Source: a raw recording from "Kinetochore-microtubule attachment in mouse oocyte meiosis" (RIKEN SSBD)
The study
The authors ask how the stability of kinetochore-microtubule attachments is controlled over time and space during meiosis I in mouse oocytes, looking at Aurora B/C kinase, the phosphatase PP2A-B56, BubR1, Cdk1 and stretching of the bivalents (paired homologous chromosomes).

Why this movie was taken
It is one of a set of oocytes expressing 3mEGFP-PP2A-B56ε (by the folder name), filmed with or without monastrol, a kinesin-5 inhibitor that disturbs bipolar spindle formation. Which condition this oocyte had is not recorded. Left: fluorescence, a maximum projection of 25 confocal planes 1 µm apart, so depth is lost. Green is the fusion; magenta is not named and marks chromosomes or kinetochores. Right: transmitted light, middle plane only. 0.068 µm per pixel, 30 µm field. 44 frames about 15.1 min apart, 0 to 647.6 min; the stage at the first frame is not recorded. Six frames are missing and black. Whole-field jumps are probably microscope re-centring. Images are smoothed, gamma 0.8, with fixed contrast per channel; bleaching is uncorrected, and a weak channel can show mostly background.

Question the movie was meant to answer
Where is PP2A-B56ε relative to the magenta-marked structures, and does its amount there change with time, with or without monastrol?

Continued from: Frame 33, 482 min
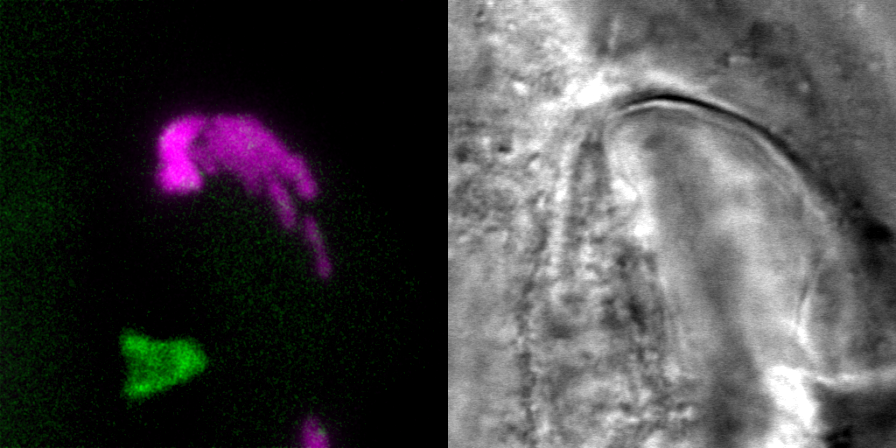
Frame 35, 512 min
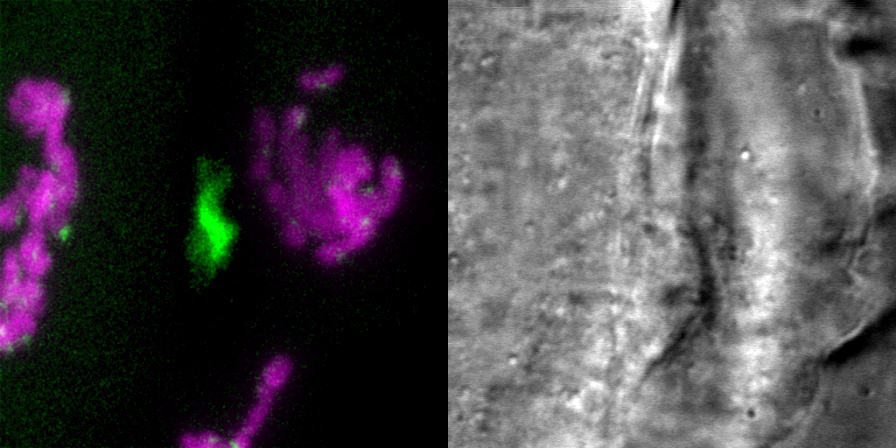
The oocyte has divided its homologues into two sets, and polar body extrusion now looks well advanced. With the field shifted, the partner set that was missing from view appears in the granular oocyte cytoplasm, while the other lies in the organelle-poor lobe. The PP2A-B56ε patch sits between them, close to the boundary separating the two compartments. It changed from a wedge to a Y at 497 min and is now a narrow band about 9 µm long, with about 20% more total signal than at 467 min. This strengthens the central-spindle or midbody reading over debris, with furrow compression probably reshaping it while phosphatase is retained. Abscission cannot be judged.

Segregation looks untidy: the oocyte set straggles over about 18 µm, and a stretched chromatin piece lies apart near the boundary. It is probably one of the pieces strung along the polar body cortex since 452–467 min, so scattering of that set fits at least as well as lagging, though the field shift leaves its identity uncertain.

Chromosomes in the lobe are loosening into separate rods, and small PP2A-B56ε foci reappear in both sets, including one distinct spot at the oocyte set's edge. Rising Cdk1 activity on the way to meiosis II could be restoring kinetochore binding, but denser packing may have hidden foci earlier.

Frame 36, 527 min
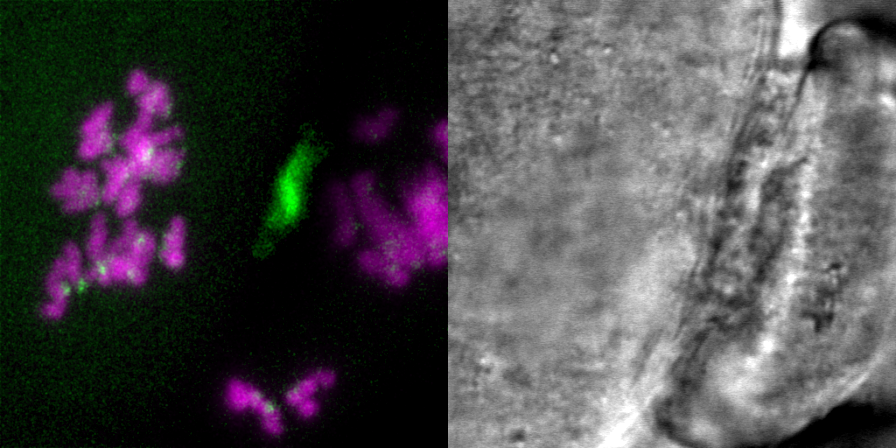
The oocyte set is probably resolving into meiosis II chromosomes without passing through interphase: the chromatin stays condensed and no nucleus forms. The straggling mass has opened into distinct rods and multi-armed bodies over about 17 by 9 µm, as dyads would look with arms splayed but sisters still joined at their centromeres. No metaphase II plate has formed.

PP2A-B56ε foci are clearer on several of these bodies, notably at the lower end of the set. This supports renewed kinetochore loading, probably as Cdk1 activity rises again, although loosening also makes foci easier to see.

Cytokinesis has progressed: the lobe has a sharper, rounded margin beside the oocyte. The PP2A-B56ε band has thinned and lies along that boundary, supporting a compressed spindle midzone, but abscission remains unproven.

The stretched outlying piece now appears as two bodies in a V, with foci near where they meet, so it is probably one or two outlying dyads. They project near the lobe's base; which cell will inherit them is unclear.

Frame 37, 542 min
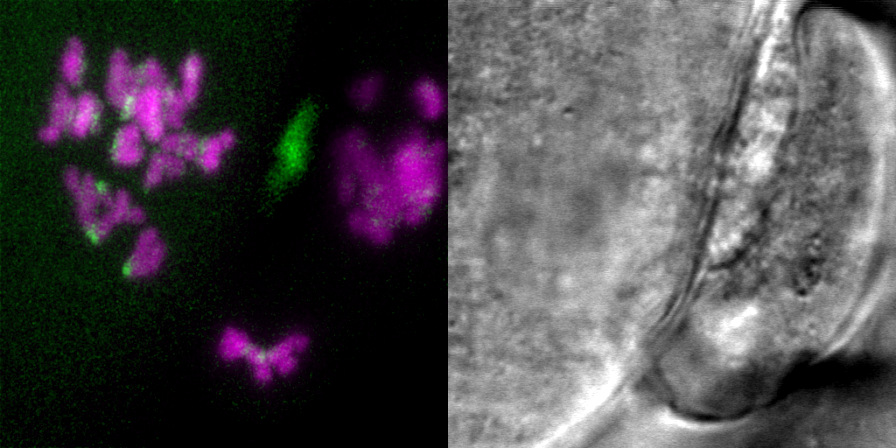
The oocyte's chromosomes are loosening further into meiosis II dyads rather than gathering on a plate. The set has widened from about 10 to 13 µm and broken into several clusters of rods and splayed-arm bodies, with no shared axis, so a bipolar meiosis II spindle has probably not organised them yet.

PP2A-B56ε is clear on several of these dyads, with the brightest spots at the ends or edges of the lower ones. Kinetochore loading therefore again precedes visible alignment, as it did in meiosis I.

Its midzone band has dimmed and shortened from about 10 to 8 µm, probably as the central spindle compacts or disassembles. A sharp double contour now separates oocyte from polar body in the middle plane, though a thin bridge could persist. Polar body chromatin has drawn into a rounder, less resolved mass.

The outlying V has closed into one multi-lobed body, its foci still central, so one or two dyads remain possible. It projects over the polar body side, its likelier destination.

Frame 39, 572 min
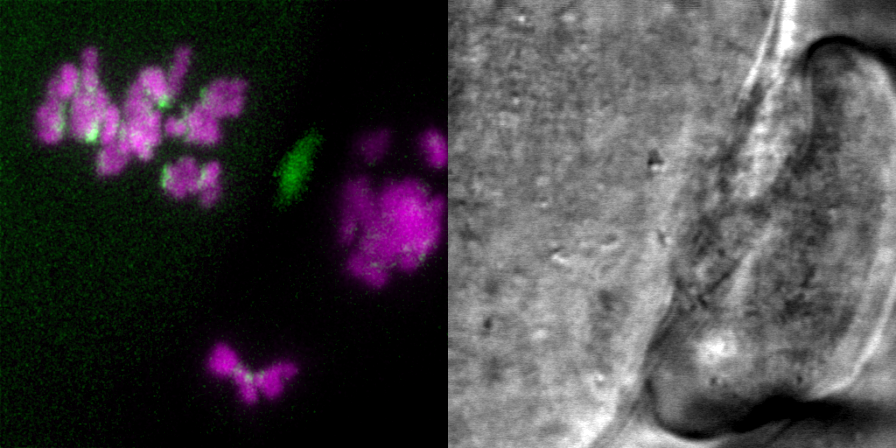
The oocyte's meiosis II dyads are being gathered, probably as microtubules assemble around them again, but they are not yet aligned on a plate. The separate lower clusters seen at 542 min joined the rest by 557 min, making a slanting chain with some rods side by side. By 572 min the set forms a staggered band, with its longer spread down from about 16 to 14 µm. At 557 min one dyad lay apart as a clear V with PP2A-B56ε at its apex, as expected for telocentric sisters joined at their centromeres; it is no longer identifiable on its own.

PP2A-B56ε remains as discrete foci on several dyads and is building up: the strongest foci are about 25% brighter than at 542 min. Loading is therefore rising before alignment, as in meiosis I. Its midzone band has dimmed and shortened further, from about 7 to 6 µm, supporting central spindle disassembly.

The polar body chromatin stays clumped. The outlying body has splayed again around its central foci, which could be one dyad or two overlapping. The oocyte–polar body contour is less distinct, perhaps through a focal shift, so abscission remains unproven.

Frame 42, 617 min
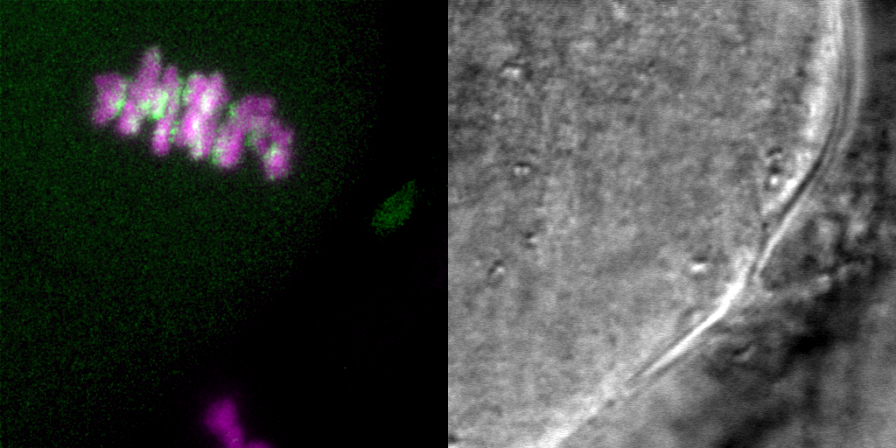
The oocyte has assembled what looks like a metaphase II plate, so a bipolar meiosis II spindle has probably formed. At 587 min the dyads were already in a slanting, uneven chain. By 617 min they stand side by side as short rods in a band about 14 µm long and 5 µm thick. The band runs roughly at right angles to the nearby cortex, implying a spindle lying parallel to it, as is usual in mouse eggs, though microtubules are unlabelled.

PP2A-B56ε now shows more numerous foci, about 40% brighter than at 572 min, many near the middle of the band, where paired sister kinetochores should lie with arms pointing outward. The rise was already under way at 587 min, before the field shifted, so recruitment probably explains much of it, although a new imaging depth could contribute. Some streaks follow the rods. Alignment therefore has not removed the phosphatase.

The midzone remnant has shrunk from about 6 to 4.5 µm, dimmed, and projects just outside the oocyte's edge, suggesting a disassembling midbody on the polar body side. The outlying body also projects outside, supporting its loss from the oocyte. Abscission remains unproven.

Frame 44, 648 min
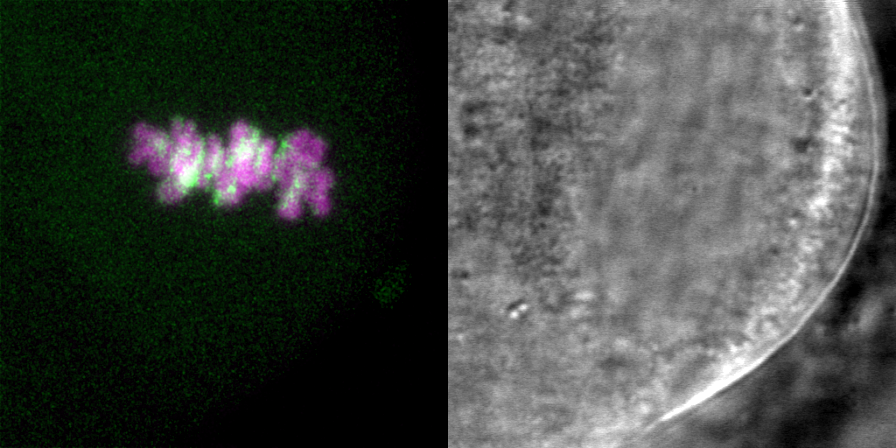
The oocyte is holding a metaphase II plate, probably through continued small attachment corrections. At 633 min one dyad jutted toward a pole and the plate's inner-to-cortical row opened at its cortical end; by 648 min the dyads had closed into a band again, about 14 µm long. Around it, an organelle-poor zone elongated roughly parallel to the cortex has become visible, supporting a cortex-parallel spindle, although a focal shift may have revealed it. No sister separation is seen, consistent with the arrest that eggs normally maintain until fertilisation.

PP2A-B56ε remains concentrated within and between the aligned dyads, with some foci overlapping into patches and no dimming since 617 min, so alignment has not visibly removed it. The fading midzone remnant is now barely above background, fitting near-complete disassembly.

Anaphase I about 7 h after germinal vesicle breakdown is not unusual for mouse oocytes. That timing and a successful division argue against sustained, effective kinesin-5 inhibition, but the treatment remains unknown.

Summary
Oocyte meiosis divides homologues first, then holds sister chromatids together at metaphase II until fertilisation. This prophase-arrested oocyte broke down its germinal vesicle within 15 min and condensed its chromatin, the magenta signal, into bivalents that spread into a ring by 136 min. Unlabelled microtubules probably moved them. At 181 min most kinetochores faced inward. Signs of biorientation appeared from 196–211 min, and by 271 min many bivalents were elongated between opposite PP2A-B56ε foci. A loose plate formed from 301 min and tightened through 407 min.

Homologues probably began separating between 407 and 422 min. Distinct kinetochore foci were gone by 452 min, when a bright PP2A-B56ε patch had appeared away from the chromatin, probably the central spindle. By 512 min two chromosome sets lay on either side of it as a polar body formed. The oocyte's chromosomes stayed condensed, regained foci, and formed a metaphase II plate by 617 min, held at 648 min while the patch faded.

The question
Mostly answered for this oocyte. PP2A-B56ε is diffuse at 0 min, then concentrates at the tips of bivalents, where telocentric kinetochores should lie. The strongest foci brighten steadily, about eightfold above cytoplasm from 75 to 346 min, level off to 407 min and dip by 422 min. From about 271 min a weaker pool also builds on the chromatin between foci. The cytoplasmic signal falls meanwhile, so this is redistribution, not more fusion, and uncorrected bleaching would hide a rise. In other work endogenous PP2A at oocyte centromeres likewise increases through prometaphase I (PMC12436617). Foci are lost to view by 452 min, return by 512 min and roughly double by 617–648 min.

Loading begins before biorientation and continues on elongated bivalents. Another oocyte of the set kept its bivalents around a common interior, foci inward, to 663 min, as a monopole would; its foci also brightened greatly. Bipolar stretching is therefore probably not needed for the rise. A second dividing oocyte resembled this one, but a third had bright foci by 75 min that dimmed as its bivalents stretched, so timing varies. Treatments are unrecorded, so monastrol's effect is not directly shown, though this oocyte's division argues against effective inhibition.

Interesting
First, PP2A-B56ε probably moves to the anaphase central spindle (452–512 min), where KIF4A and PP2A-B56 act together in human cells (PMC7108865). In the second dividing oocyte the patch began as a weak band between separating chromosome sets while kinetochore foci faded. It could regulate midzone assembly. I am confident of the location, less of a transfer from kinetochores. Microtubule and KIF4A staining, photoconversion of tagged B56ε, and KIF4A depletion would test this.

Second, some chromatin lay apart from the main sets after anaphase. Pieces were strung along the polar body cortex from 452 min, and one or two dyads stayed apart from 512 min and probably entered the polar body. The separation is clear, the continuity across field shifts less so. This could be harmless scattering of the polar body set or missegregation, perhaps favoured by overexpressed phosphatase stabilising wrong attachments. Chromosome counts in eggs across expression levels, against uninjected controls, would test it.

Third, PP2A-B56ε is lost at anaphase I and rebuilds within and between metaphase II dyads. Shugoshin Sgo2, which recruits PP2A-B56, is likewise displaced at meiosis I exit and returns at high levels (PMC12436617), so part of this pool may sit at inner centromeres. The same study finds cohesin protection largely absent in metaphase II, so such a pool need not be protective. Confidence is low because of overlap in projection. High-resolution imaging with SGO2 and outer-kinetochore markers, plus BubR1- or SGO2-binding mutants, could separate the pools.

